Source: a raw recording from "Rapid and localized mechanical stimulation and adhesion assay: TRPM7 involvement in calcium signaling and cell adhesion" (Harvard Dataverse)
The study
The authors built a device that vibrates a glass probe on a soft gel close to a cell, and used it to study calcium signalling in human umbilical vein endothelial cells (HUVECs). One series varies the gel coating; the other compares siRNA against the ion channel TRPM7 with non-targeting siRNA.

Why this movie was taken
It is one of many recordings in the siRNA series, collected to compare calcium before and after stimulation between treatments. It was not chosen as an example. This field received TRPM7 siRNA 2 days earlier (from the file name), on fibronectin-coated 20 kPa polyacrylamide at 37 °C. Left: DIC. Right: YPet/ECFP ratio of the Cameleon calcium sensor, log colour scale (blue <=1.5, cyan 2.0, green 2.7, yellow 3.7, red >=5; higher means more calcium). Brightness follows sensor fluorescence; colour in dim areas is unreliable. 40x widefield; pixel size about 0.4 µm (inferred). 27 unevenly spaced frames: 1-7 every 30 s (0-180 s), 8-21 every 6-7 s (311-396 s), 22-27 every 30 s (to 576 s). The stimulus (about 207 Hz, probe about 6 µm from the cell edge) fell in the unfilmed gap between frames 7 and 8; probe position was not logged. No bleach or drift correction.

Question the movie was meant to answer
Does the calcium ratio in the cell differ before and after the probe vibration, and if so where and for how long?

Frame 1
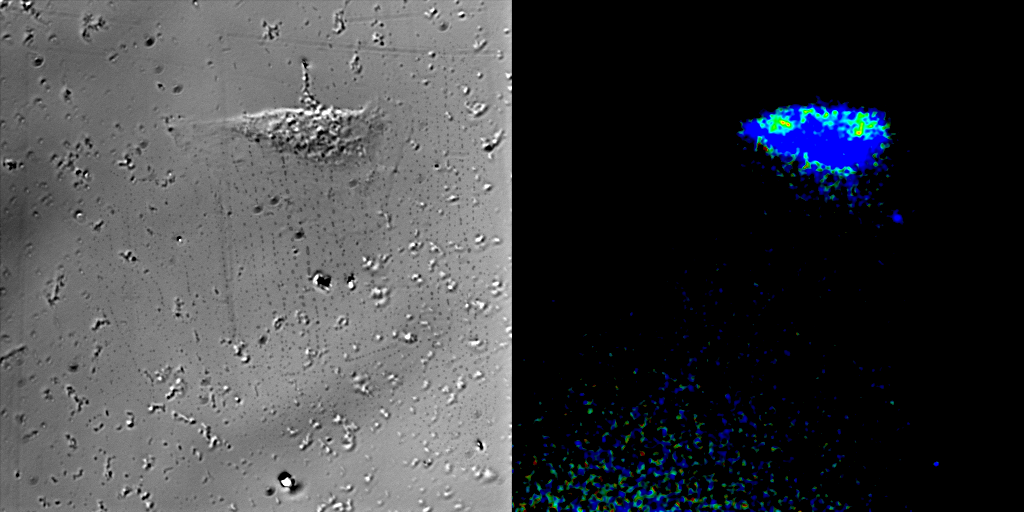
A single human endothelial cell grips fibronectin on a compliant gel, probably through integrin adhesions that its actomyosin cytoskeleton pulls against. DIC shows a thick, granular body set toward one side of a larger, roughly triangular cell. From the body a very thin lamella spreads about 30 µm over the gel, while a narrow beaded process, possibly a retraction fibre, projects from the opposite long side and a thin tail leaves one end. This front-back shape suggests that the lamella is the front and the edge bearing the beaded process is the rear. No neighbour touches the cell, so any response should not depend on signals passed through cell junctions.

Endothelial cells generally hold cytosolic calcium near 100 nM by pumping it out of the cell and into the ER. Force can raise it by opening membrane channels or by triggering ER release through IP3 receptors. Calcium binding to Cameleon's calmodulin strengthens energy transfer from ECFP to YPet, raising the ratio. The vibrating probe will shake the gel beside the cell, testing whether strain carried through its adhesions triggers calcium signalling when TRPM7, a calcium- and magnesium-permeable channel-kinase, has been targeted. Knockdown in this cell is not shown.

Before stimulation, most of the central cell body sits at the bottom of the ratio scale, consistent with low resting calcium. Patches of about 2-4 lie near both ends along the rear edge. They could be local calcium elevations, but uneven thickness or imperfect background subtraction could also produce them; one frame cannot decide. The speckled fringe is the base of the lamella, too dim for its ratio to be read.

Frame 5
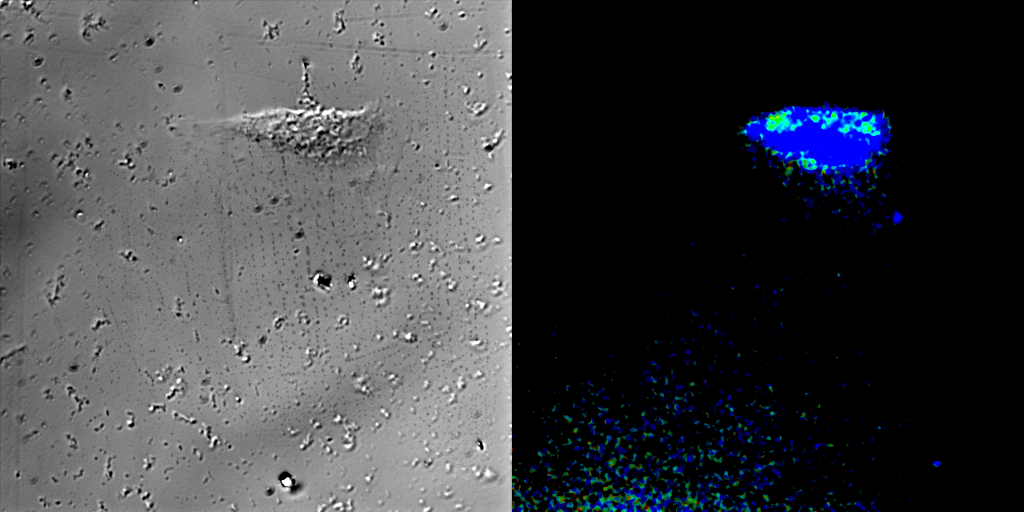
The cell keeps its calcium low across these five pre-stimulus frames (0-120 s by the stated schedule). The central body stays at the bottom of the ratio scale, with no spike or spreading wave, so pumps and leak appear balanced. Ratios at or below 1.5 look alike here, and sparse sampling could miss brief events.

The higher-ratio patches recur in the same places along the rear edge. That persistence weakens the idea of brief ER release puffs, which in other cells usually fade within about a second. A fixed cause, such as cell thickness, is more likely, though a standing local calcium gradient remains possible. The zone is not constant, however: the share of the body reading above about 1.7 falls from roughly 32% to 24%, mostly near the blunt end, before any stimulus. Calcium removal could do this, but so could YPet bleaching under the repeated exposures.

The cell is probably creeping toward its lamella. Its rear edge and granules advance about 0.3 µm over the gel in 120 s while the far end of the beaded process stays put, and the thin lamella margin is remodelled from frame to frame. A front that remodels while the rear follows, with a fibre left anchored behind, is how slowly migrating cells behave.

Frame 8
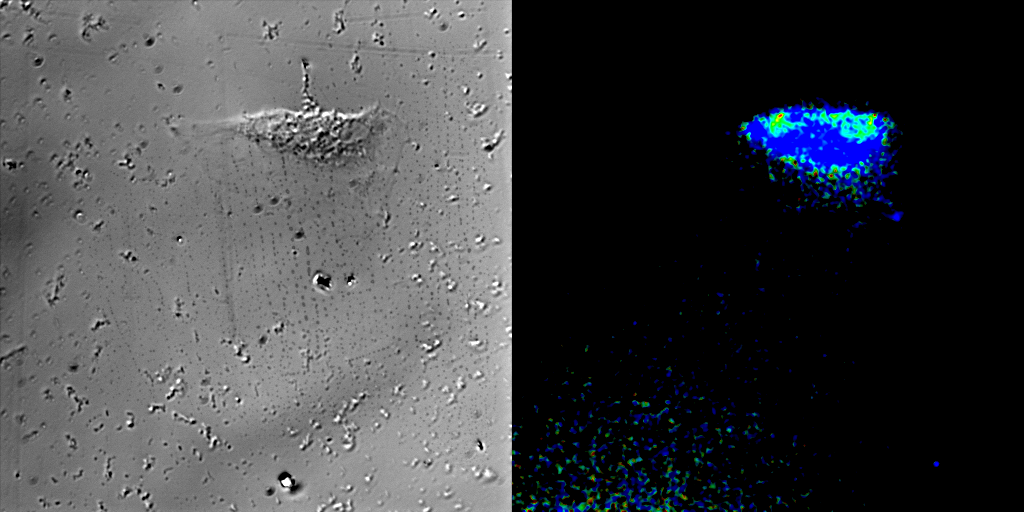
The cell shows no large, cell-wide calcium rise after the vibration. By the stated schedule this is frame 8, the first after the stimulus, at about 311 s rather than 155 s. Much of the central body remains at the bottom of the ratio scale, with only a few higher specks.

The higher-ratio zone along the rear edge is broader: about 35% of the body reads above 1.7, against 25% at 180 s, nearly all of the gain near the blunt end. Averaged over the body, the displayed ratio rises only about 4-5%. This could be a modest residual elevation from channel entry or ER release. However, the zone was almost as broad (32%) at 0 s, so YPet recovering from bleaching during the unlit pause, or a focus change, could also explain it.

Loose debris has been cleared from the gel just beyond the lamella's tip, starting within about 10 µm of its margin. The probe probably touched down there, on the side facing away from the zone that rose. In HUVECs on an earlier version of this device, strain was largest nearest the probe, and all untreated cells responded, 80% of them globally (PMC3203865). Two TRPM7-siRNA cells filmed in this series rose by about 40-50% in their first frame, so siRNA alone does not guarantee silence. As imaging restarted at the end of stimulation, a response of that kind should be visible here; a briefer one could be missed.

The rear edge has advanced about another 0.4 µm since 120 s, without detachment or abrupt contraction.

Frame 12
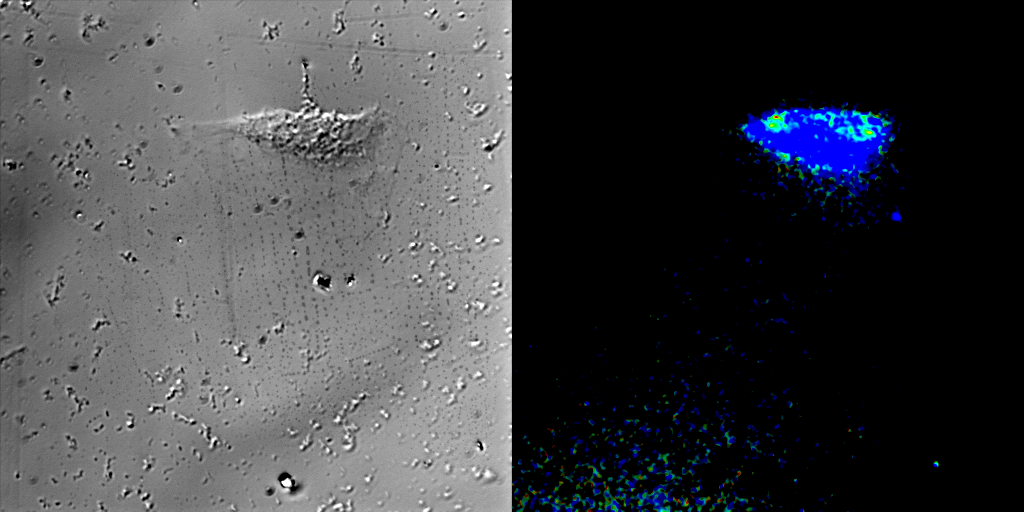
The cell returns to its pre-stimulus ratio pattern, with no new calcium spike, wave or oscillation. By the stated schedule these five frames cover only about 25 s (311-336 s), so the 6-7 s sampling should catch most cell-wide transients, though not brief local puffs.

The higher-ratio band along the rear edge thins at every step: the share of the body above 1.7 falls from about 35% to 22%, slightly below the 25% seen before the stimulus. The blunt end declines throughout, while the tapered end loses most of its signal in the last frame. The central body stays at the bottom of the scale. If the band held residual calcium from the vibration, PMCA and SERCA pumps could be clearing the last of it, as happens in other endothelial cells. But the first pre-stimulus frames showed a similar fall with no stimulus, so YPet bleaching under renewed exposure is at least as likely.

The patches near both ends persist in place, again favouring a fixed cause. The cell body creeps on by only about 0.1 µm and the beaded process stays anchored, so no delayed contraction accompanies this decline.

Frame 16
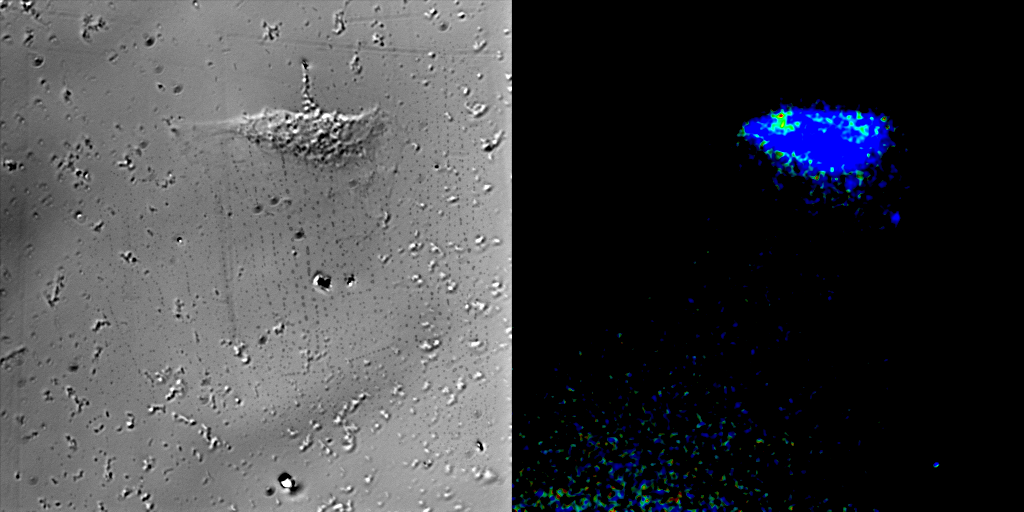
The cell stays in a low-calcium state, with no delayed spike, wave or oscillation. By the stated schedule this interval is about 25 s (336-361 s). The central body remains at the bottom of the ratio scale, so any elevation left there must be small enough to fall below the scale's floor. In other endothelial cells, emptying the ER can open Orai channels through STIM1 and sustain a calcium plateau for minutes; no cell-wide plateau of that kind is visible here. Knockdown cannot be credited for this from one cell.

The earlier decline continues slowly, with flicker, mainly in the blunt-end patch. That patch is now smaller than in any pre-stimulus frame. Pumps clearing a leftover rise would be expected to stop at the resting level, so a slow optical or bleaching drift fits this undershoot better, though a real fall in calcium near the edge is not excluded. The patch near the tapered end persists, and its spot near 5 comes and goes, probably through ratio noise.

The rear edge advances by about another 0.1 µm and the beaded process stays anchored, with no sign of a delayed contraction.

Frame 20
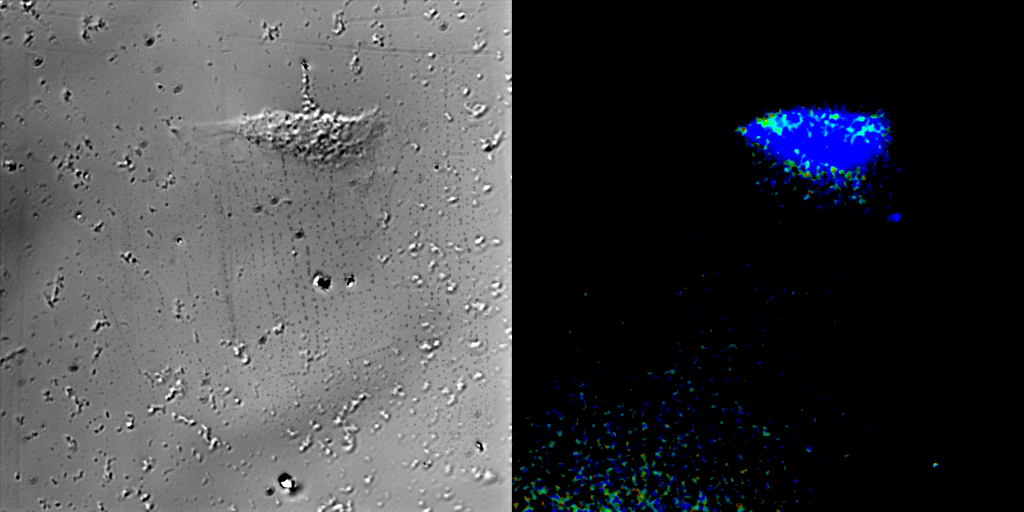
The cell still holds cytosolic calcium low, with no delayed wave or oscillation over about 28 s (361-389 s by the stated schedule). The central body stays at the bottom of the ratio scale, so pumping and leak appear balanced there.

The brightest patch near the tapered end drops from about 4-5 to near 2.5 within one frame, then partly returns along the same edge. Migrating endothelial cells can fire brief local calcium pulses that activate myosin and pull the edge in, but no sudden edge movement accompanies this change. The opposite fringe flickers just as much, so ratio noise in thin or dim cytoplasm is the likelier cause.

The patch near the blunt end now fluctuates without further loss, so the decline after the gap has levelled off. Finished clearance would look like this, but so would YPet bleaching that has come into balance with recovery, so the plateau does not separate them. The rear edge creeps about 0.1 µm toward the lamella and the far end of the beaded process stays anchored, as expected of a slowly moving cell whose adhesions hold.

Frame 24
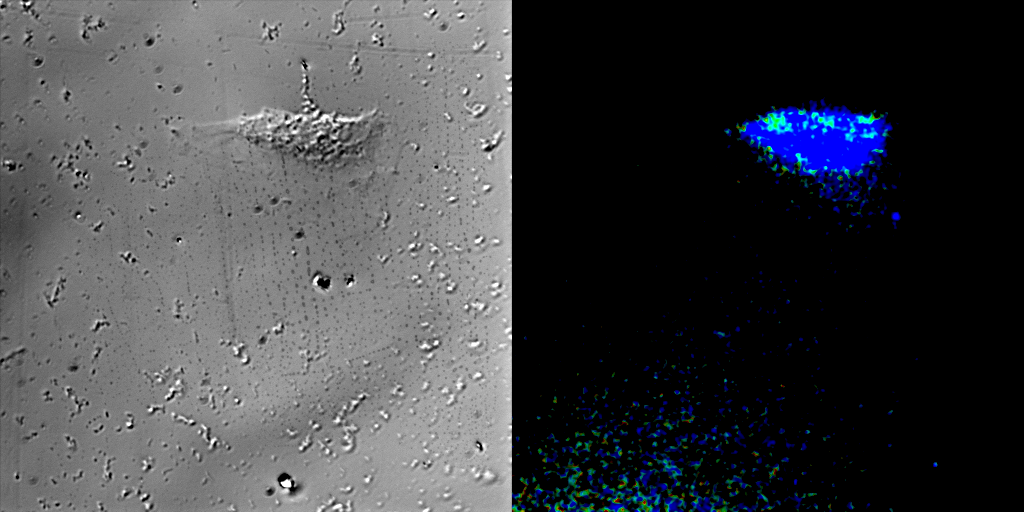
The cell keeps its cytosolic calcium low, with no late wave or sustained rise over about 97 s (389-486 s by the stated schedule). The central body remains at the bottom of the ratio scale. Sampling slows back to 30 s after the first step, so a transient of 10-20 s, as endothelial calcium spikes can be, could now fall between frames.

The blunt-end patch strengthens to about 2.7-3 and weakens again, while islands along the rear edge merge and split. These swings match earlier flicker. The patches' fixed positions still fit uneven thickness better than repeated ER release, though a small standing gradient is not excluded.

The rear edge moves on by about 0.2 µm toward the lamella while the far end of the beaded process stays fixed, so the process is being drawn out slightly, as an anchored retraction fibre would be. The faint folds on the side opposite the beaded process belong to the thin lamella. Its margin was already being remodelled before the stimulus, so their changes probably reflect ordinary front activity rather than a response, although focus also varies. The lamella is too dim for Cameleon to report its calcium.

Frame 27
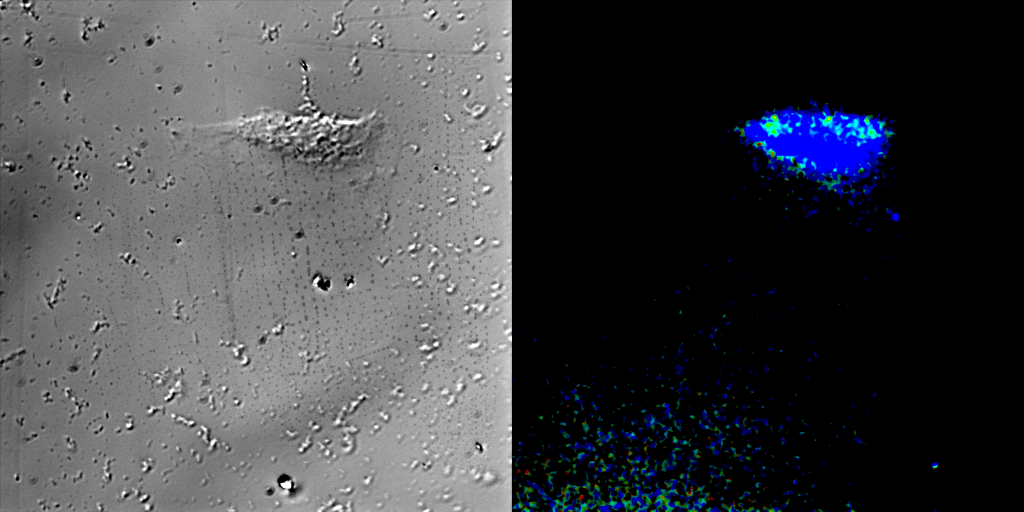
The cell ends the recording still holding cytosolic calcium low, with no late wave or sustained rise over these 90 s (486-576 s by the stated schedule). The central body stays at the bottom of the ratio scale. The patches near both ends persist in place, and a spot near 4-5 by the tapered end appears and fades within the usual flicker.

Calcium outside a cell is roughly 10,000 times higher than inside, so a lasting membrane tear should flood the sensor. The low ratio and intact cell argue against lasting damage from the probe. The cell also keeps moving: its rear edge gains about another 0.3 µm toward the lamella, bringing the advance since 0 s to about 1-1.5 µm, at much the same average rate before and after the stimulus. Because the far end of the beaded process has not moved, the process has lengthened by about as much. The lamella margin keeps remodelling, so the front probably remains active.

The cell therefore shows no clear lasting before-after difference in calcium or movement. A very brief response before filming restarted, or a rise staying below 1.5, remains possible. No agonist tests whether this cell could respond, so its quietness cannot be assigned to TRPM7 loss.

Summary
This isolated endothelial cell holds cytosolic calcium low, presumably by balancing leak against PMCA and SERCA pumping. It has a thick body, a thin lamella spreading about 30 µm on one side, and an anchored beaded process on the other, so it is probably migrating toward the lamella. Shaking the gel should strain its adhesions and might open channels or trigger ER release. Cameleon reports any sizeable rise as a higher ratio.

From 0 to 180 s, the central body stayed at the bottom of the ratio scale, while patches of about 2-4 persisted along the rear edge. The share of the body above 1.7 fell from about 32% to 25%. In the first post-stimulus frame (about 311 s; label 155 s) it was 35%, mostly from the blunt end. It fell to about 22% by 336 s and levelled near 15-20% from about 361 s. The central body remained low through 576 s, with no cell-wide spike, wave or plateau. The rear edge crept about 1-1.5 µm toward the lamella over the whole movie, at much the same average rate before and after the stimulus, without detachment or abrupt contraction.

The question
The movie answers partly. The cell shows no large or lasting before-after difference: the central body is at the scale's floor at 0 s, about 311 s and 576 s. The only candidate is the broader rear-edge zone at about 311 s, a rise of about 4-5% in the body's displayed ratio, gone by about 336 s. An earlier study with this type of device counted changes within 10% as no response (PMC3203865), although the scale's floor may compress the change here. The zone was nearly as broad at 0 s and then shrank without a stimulus, so YPet bleaching and recovery, or focus, could explain it. Debris cleared from the gel beyond the lamella's tip suggests that the probe acted on the side away from this zone.

Other cells show what a response looks like. One non-targeting cell rose from about 2.3 to 4.9 and recovered within about 20 s; another rose only from 2.2 to 2.5. Two TRPM7-siRNA cells rose from about 2.2 to 3.0-3.3 in the first frame and higher later. A response of the larger kind would have been seen here, as imaging restarted when stimulation ended. A briefer one, or changes below 1.5, would be missed. Because siRNA-treated cells can respond, and knockdown and responsiveness were not checked in this cell, its quietness says nothing specific about TRPM7.

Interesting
1. The cell keeps a higher ratio along its rear edge throughout. This could be a standing calcium gradient from local entry or ER, which in migrating cells might support rear contraction; an effect of cell thickness or background subtraction is more likely. Confidence in a gradient is low. Image a calcium-insensitive FRET control in the same cell type, then remove external calcium.

2. The cell's lamella margin is remodelled throughout, including before the stimulus, so the folds there are probably ordinary front activity, perhaps Rac-driven actin, rather than a response. I am fairly confident that the margin changes, less so about whether it advances, because focus also varied. Film LifeAct with TIRF, with and without a Rac inhibitor, and include unstimulated cells.

3. The beaded process lengthens by about 1-1.5 µm because its far end stays fixed while the rear edge moves away. This fits an anchored retraction fibre; its beads might be migrasomes, which form on such fibres (PMC11473597). I am fairly confident of the stretching, unsure of the beads. Label membrane, integrin and tetraspanin-4, then cut the fibre by laser and look for recoil.

